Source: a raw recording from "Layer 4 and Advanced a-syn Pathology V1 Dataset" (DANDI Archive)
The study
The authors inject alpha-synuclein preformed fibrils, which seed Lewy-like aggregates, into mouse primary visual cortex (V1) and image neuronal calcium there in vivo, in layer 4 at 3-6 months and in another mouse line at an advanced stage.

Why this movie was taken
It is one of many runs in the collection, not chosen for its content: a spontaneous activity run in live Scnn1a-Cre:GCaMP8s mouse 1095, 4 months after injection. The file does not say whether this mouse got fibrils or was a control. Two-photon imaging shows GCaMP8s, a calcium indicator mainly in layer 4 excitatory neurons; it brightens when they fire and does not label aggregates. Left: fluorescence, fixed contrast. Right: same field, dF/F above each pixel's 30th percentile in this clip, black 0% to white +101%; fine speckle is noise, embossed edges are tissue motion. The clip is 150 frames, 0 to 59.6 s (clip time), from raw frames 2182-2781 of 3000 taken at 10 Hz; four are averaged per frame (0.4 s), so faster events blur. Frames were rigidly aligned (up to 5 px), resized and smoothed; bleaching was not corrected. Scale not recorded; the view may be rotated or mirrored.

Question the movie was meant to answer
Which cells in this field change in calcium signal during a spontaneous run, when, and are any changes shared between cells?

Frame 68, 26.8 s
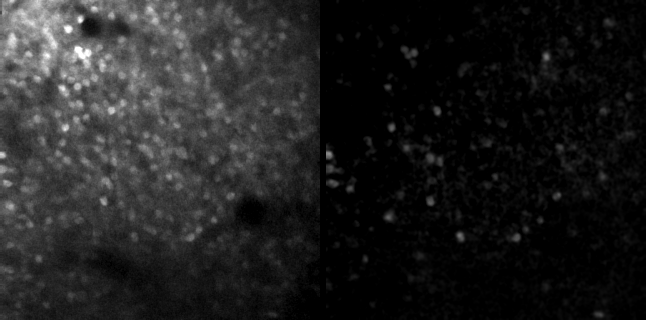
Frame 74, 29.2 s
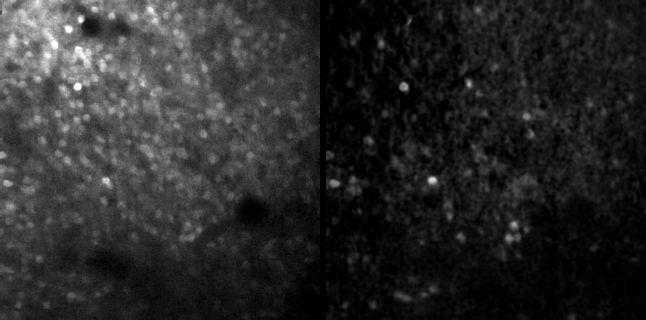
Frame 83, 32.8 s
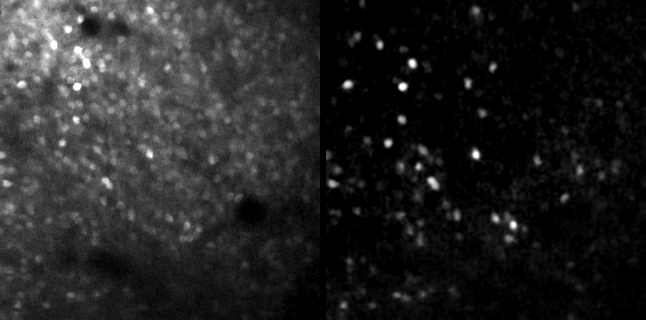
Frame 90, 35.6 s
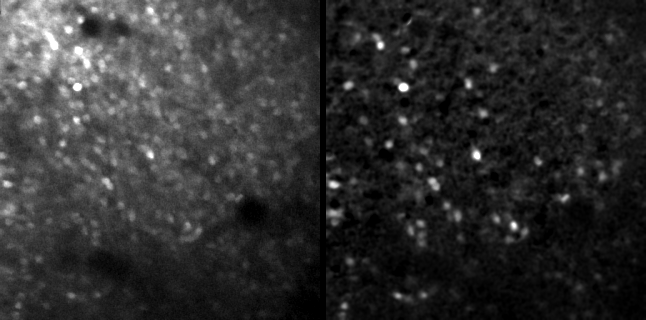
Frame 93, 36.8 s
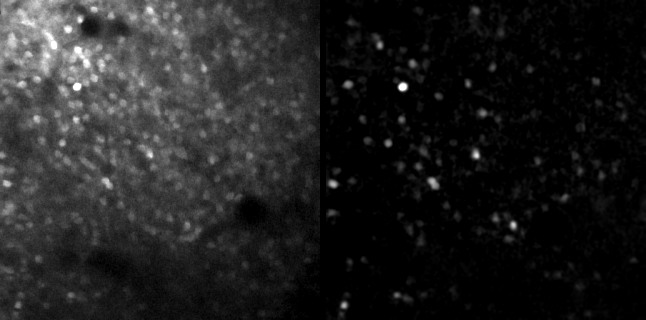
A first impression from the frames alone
Ten-second shared plateau of about 30 layer 4 neurons, starting from near silence. Seen in frames: almost no soma is raised at 28.8 s. About 20 are raised by 29.6 s and about 36 by 32.0 s. The number stays near 30 until 36 s and falls to a few by 40 s. Quiet somata keep their pattern, and the same somata remain visible before and after. Established knowledge: GCaMP8s decays far faster than ten seconds, so the plateau implies repeated spiking. Inference: a lasting external or arousal-related drive selected a fixed subset. This differs from the loose, staggered recruitments near 7.6 and 12.8 s. A gaze shift, a change in light, locomotion or an abnormal network state are all possible causes.

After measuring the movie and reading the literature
Dozens of visual cortex neurons share one on-period
After about two quiet seconds, 30 to 40 of about 400 scattered neurons in one mouse's visual cortex switched on over one to three seconds, stayed on for about eight seconds and switched off again; the cause was not recorded.

The cause of this event cannot be tested: eye, running, light and treatment records are not available. What is seen is a shared on-period of layer 4 excitatory neurons in one spontaneous run.

For about two seconds almost no cell is raised (2-3 of 414 at 27.2-28.8 s). Then 13 are active at 29.2 s, 36 by 30.4 s, about 40 until 36.4 s; after a dip and return, 4-7 remain at 40 s. Choosing cells from the mean image, blind to activity, gives the same course. A single rule scanned over all onsets finds 40 of 414 cells joining here (30 of 398 with the blind list), against 14 (9) at the next best time and 18 (17) for the shuffles' 99th percentile. Neuropil weight does not matter. The first reader's 'about 30' is fair.

Two refinements. Recruitment is staggered: 28 of 40 cells start within 1.2 s, the rest over several seconds, and endings are looser, with 17 of 40 at 38.8-39.6 s; the median on-time is 8.4 s. And active cells do not fluctuate together (pair correlation 0.04). It is a shared window, not synchronous bursts.

Renewed firing is inferred: isolated transients in the clip half-decay in 0.8-2.8 s. Four-frame averaging hides its pattern but cannot make an 8-s plateau. Focus change is unlikely: quiet tissue keeps its structure and 47 of 398 blind-chosen cells rise, against 2-14 in control windows. But slight defocus would escape that test, and the registration jumps by about 0.8 px at onset, which may mark a small movement.

'Fixed subset' is not established. In the partly overlapping field of the same mouse's other runs, about 1 of 15 member cells clearly rises again.

Repeats are few. The sharp onset recurs in 1 of 5 other movies, the same mouse's second spontaneous run (33 of 385 cells, shuffle limit 24), with its offset only at chance level. Two grating runs pass just the smaller on-and-off rule; two other mice show nothing clear. My first count of 3 of 5 was too generous.

An ordinary viewing, movement or arousal epoch is the best reading, about 70%. Motion tracks block edges in 2 of 6 movies only. The nearest known result is sustained 'Active' cells after fidgets, in data including Scnn1a mice (PMC9512619); V1 ensembles spanning spontaneous and evoked activity are also known (PMC8376248). What is left is a single-trial example with a shared end. No fibril effect can be argued, and no source paper was found.

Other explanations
Light or monitor change (about 8%): mean brightness rises at 29.2 s, but similar troughs and rises near 7, 12, 17, 40 and 52 s bring no plateau. Focus shift or motion (about 8%): onset jump and weak sensitivity to defocus for; no step-and-return in quiet structure, staggered onsets, many more gains than losses against. Intrinsic ensemble persistence (about 10%): compatible, untested. Fibril-driven state (about 3%): treatment unknown, no group comparison possible. Slow indicator decay after one burst (about 1%): against the in-clip half-decays of 0.8-2.8 s and a median 95% of on-time above half maximum; decays were measured on selected isolated events, not on these cells after strong firing.
Processing: four-frame averaging hides bursts under 0.4 s, so continuous firing cannot be told from repeated bursts; it cannot create an 8-s plateau. The 30th-percentile baseline and display damping do not create it, since it is in the left-panel fluorescence too. The 60-s excerpt limits recurrence: only 600 of 3000 raw frames were seen.

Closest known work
Nearest: PMC9512619 (passages opened): fidgets in mouse visual cortex, with Scnn1a layer 4 mice included; 12% of cells 'Active', raised throughout the roughly 6-s post-fidget window, 21% depressed. Same: a sparse sustained rise. Differs: aligned to filmed behaviour and averaged, no shared offset in the passages read. PMC8376248 (passages opened): V1 layer 2/3 ensembles shared by spontaneous and evoked activity; other layer, no 8-s on-period in the passages read. PMC9534749 (passages opened): saccades on a grey screen drive 66% of V1 neurons and outlast the saccade by tens of ms, too brief alone. PMC8643497 (passages opened): striatal fibrils, S1 layer 2/3, correlations raised only during whisking; different area and layer. PMC10060165 (passages opened): jGCaMP8 kinetics; the mouse jGCaMP8s decay value was not in the passages seen. Left as new: only a single-trial example in GCaMP8s layer 4 with a shared end as well as a shared start.

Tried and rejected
Neuropil contamination, shuffle chance and ROI-selection bias: rejected. Focus step or lateral motion: not supported, slight defocus not excluded. Repeats: a first count by active-cell number and by eye suggested 3 of 5 movies; the scanned rule cut this to 1 of 5 for the onset, and the count was lowered. The correlation matrices show diagonal blocks in all six movies, but slow signals give these anyway, so they are not used as repeats. Fixed-ensemble reactivation in the overlapping field of the same mouse: block maps match at up to 0.29 and 0.37 against about 0 when shifted, but about 1 of 15 members clearly rises again, blocks were chosen by eye and mean subtraction forces signs; not claimed. Motion at block edges: above null in 2 of 6 movies.

